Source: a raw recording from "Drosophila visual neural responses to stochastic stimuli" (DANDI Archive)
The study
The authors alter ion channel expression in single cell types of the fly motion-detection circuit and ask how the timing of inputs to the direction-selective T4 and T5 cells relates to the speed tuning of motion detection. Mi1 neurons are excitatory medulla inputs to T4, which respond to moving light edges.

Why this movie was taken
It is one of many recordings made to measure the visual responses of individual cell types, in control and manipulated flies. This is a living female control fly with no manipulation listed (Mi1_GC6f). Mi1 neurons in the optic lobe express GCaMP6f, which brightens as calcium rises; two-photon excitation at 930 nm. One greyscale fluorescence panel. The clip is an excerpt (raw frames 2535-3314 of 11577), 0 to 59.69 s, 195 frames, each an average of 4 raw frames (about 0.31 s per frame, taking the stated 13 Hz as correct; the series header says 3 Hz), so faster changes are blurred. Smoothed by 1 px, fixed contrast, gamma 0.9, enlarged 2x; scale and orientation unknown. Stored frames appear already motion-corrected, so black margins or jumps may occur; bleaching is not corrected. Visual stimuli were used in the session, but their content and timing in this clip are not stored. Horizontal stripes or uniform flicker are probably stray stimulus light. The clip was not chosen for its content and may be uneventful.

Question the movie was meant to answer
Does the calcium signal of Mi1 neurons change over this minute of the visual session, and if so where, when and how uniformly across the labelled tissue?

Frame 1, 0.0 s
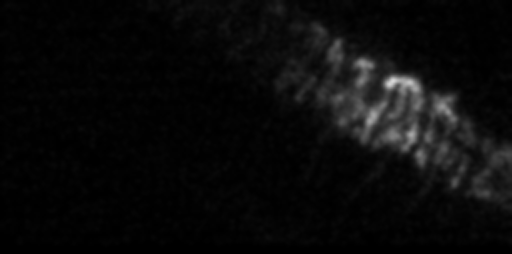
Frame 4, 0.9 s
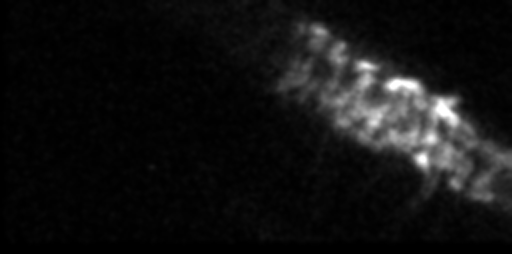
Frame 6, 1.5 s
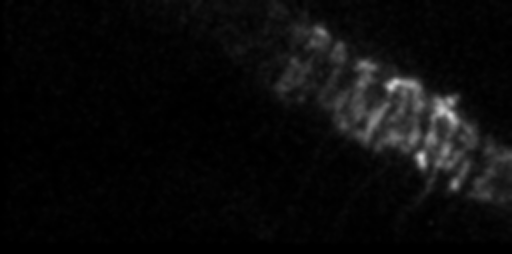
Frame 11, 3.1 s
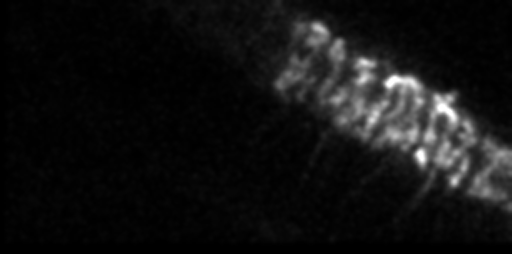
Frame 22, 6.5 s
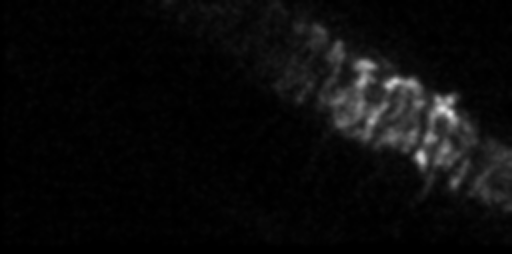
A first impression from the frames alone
Raised periods may be half of a roughly 5 s on, 5 s off cycle, with an early peak, a brief dip and then a rebuild. Frames and notes: in four of six cycles a shared rise is followed by a short drop and a second, longer rise: up at 0.9 s and down by 1.5 s, up by 31.1 and down at 31.7, up at 40.9 and down by 41.5, up at 51.1 and down at 52.0. These first rises sit at nearly the same phase of the 10 s cycle. The other two cycles start near 11.4 and 21.2-21.5 s without an obvious split. If the first rises are the true onsets, each raised half lasts about 5 s, ending near 6.2, 16.0, 26.2, 36, 46.2 and 56.6 s. The summary placed onsets after the dip in several cycles and said there was no early peak. Inference: Mi1 may make an initial on-transient, then be briefly suppressed before recovering. Tissue shift is implicated in the 0.9 and 52.0 s frames, so the dip may be movement locked to the stimulus.

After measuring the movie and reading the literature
Early dips mostly follow a flickering light
In one fly, visual neurons brightened for about five seconds in every ten while the screen appeared to flicker, and the brief early dip seen in four of six bouts is more likely an irregular response to that flicker than a built-in rise, pause and recovery, although the light trace accounts clearly for only two of the four dips.

Some tests this question needs could not be run: the stimulus is not stored, and only a one-minute excerpt averaged to 0.31 s was available. Two came out against a simple light-driven account. Subtracting predicted light responses shrinks the early dip in two of four dipped cycles but not in cycles 1 and 6, and the light lead did not repeat in either other flickering movie.

Mi1 cells prefer brightening and feed the fly's motion detectors. The first reader proposed raised periods of about 5 s in each 10 s, beginning with a peak, a brief suppression and a rebuild. The timing holds in six of six cycles. Background away from labelled tissue fluctuates 3.35 times more in the raised halves, starting at 0.5, 10.5, 20.5, 30.5, 40.5 and 50.5 s, and the band brightens by 31%. The first rises are therefore the onsets.

The early dips are real brightness changes in four of six cycles, 26-42% of the mean and shared by all regions. They are not clearly a property of onset. Dips 3-5 s after onset occur in five of six cycles and can be deeper. Second 1-2 holds the most dips, six of 16, but p = 0.08. The onset-aligned average keeps a 6% dip, p = 0.46. In the two other flickering movies, dips are not concentrated at onset.

In this fly calcium follows the light. Light leads by up to one frame (r = 0.58; 0.56 without motion), and that frame alone predicts held-out cycles at r = 0.56 (shuffle 99th percentile 0.21). All 13 larger dips together, and the five early ones, follow dimmer light than average. The link is incomplete: cycle 2 predicts a dip that is hardly there, and correlation in off halves (0.27) shows that the background is partly contaminated.

Movement may contribute: four of five dip frames are flagged, but 41.5 s is not. Regressing movement and sharpness leaves early dips in all six cycles, which counts against both movement and my reading, although one regressor may itself track brightness.

Projection is not involved (single plane). Averaging four frames cannot create a 10 s cycle, but can alias or blur flicker into irregular dips, and six bouts make chance alignment easy. Fixed registration may add small shifts.

What is seen is a schedule and irregular dips in one fly; cause is inferred. PMC13211874 already reports Mi1's transient-then-plateau step response and biphasic noise filter. Nothing new is established. Aligning the full 13 Hz recording to the stored stimulus would decide.

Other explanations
1. Built-in on-transient, suppression, rebuild (alone or beneath the flicker): about 15%. For: 4 of 6 cycles; most dips in second 1-2 (p = 0.08); cycles 1 and 6 not explained by light; early dip survives motion regression; Mi1 gives a transient then plateau to light steps. Against: 2 of 6 cycles lack it; mean-trace p = 0.46; equal or deeper late dips in 5 of 6 cycles; no onset concentration in 2 of 2 other flickering movies.
2. Movement or defocus locked to onset as main cause: about 9%. For: 4 of 5 dip frames flagged; flagged on-half frames slightly lower (0.004 vs 0.068). Against: frame 136 is clean; motion and sharpness explain 16% of variance; regression does not remove the dips.
3. Direct stray light or laser change: about 3%. Background changes are about 40 times smaller and lead by up to a frame.
4. Noise: about 1%. Region fluctuations correlate 0.84-0.98.

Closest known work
PMC13211874, opened, nearest: same cell and sensor. Mi1 GCaMP6f gives a transient then plateau to a full-field light step; noise receptive fields show a fast ON and slow OFF part. Same: sign and biphasic light-following. Differs: steps and noise bars rather than flicker bouts; no dip and rebuild in the passages read. Left as new: nothing established.
PMC7069908 review, opened: Mi1 is band-pass, from white noise and calcium imaging (citing Arenz 2017, not opened).
PMC11450186, opened: luminance gain control and 5 s flashes in other neurons; not the same case.

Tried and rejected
Box fit on band brightness gives 10.2-10.3 s, onset 0.8-1.3 s, as expected if calcium lags light. Frozen stimulus sequence: cross-cycle correlations -0.49 to 0.39 (light) and -0.54 to 0.83 (band), no consistent sign. Saturation: 0.2% of band pixels. Binomial onset concentration at four dip thresholds: p = 0.08-0.25 for second 1-2. Box fits to other3, other5 and other6 locked onto unrelated signals. Ten literature searches; the Matulis and Behnia papers were not found in the collection.

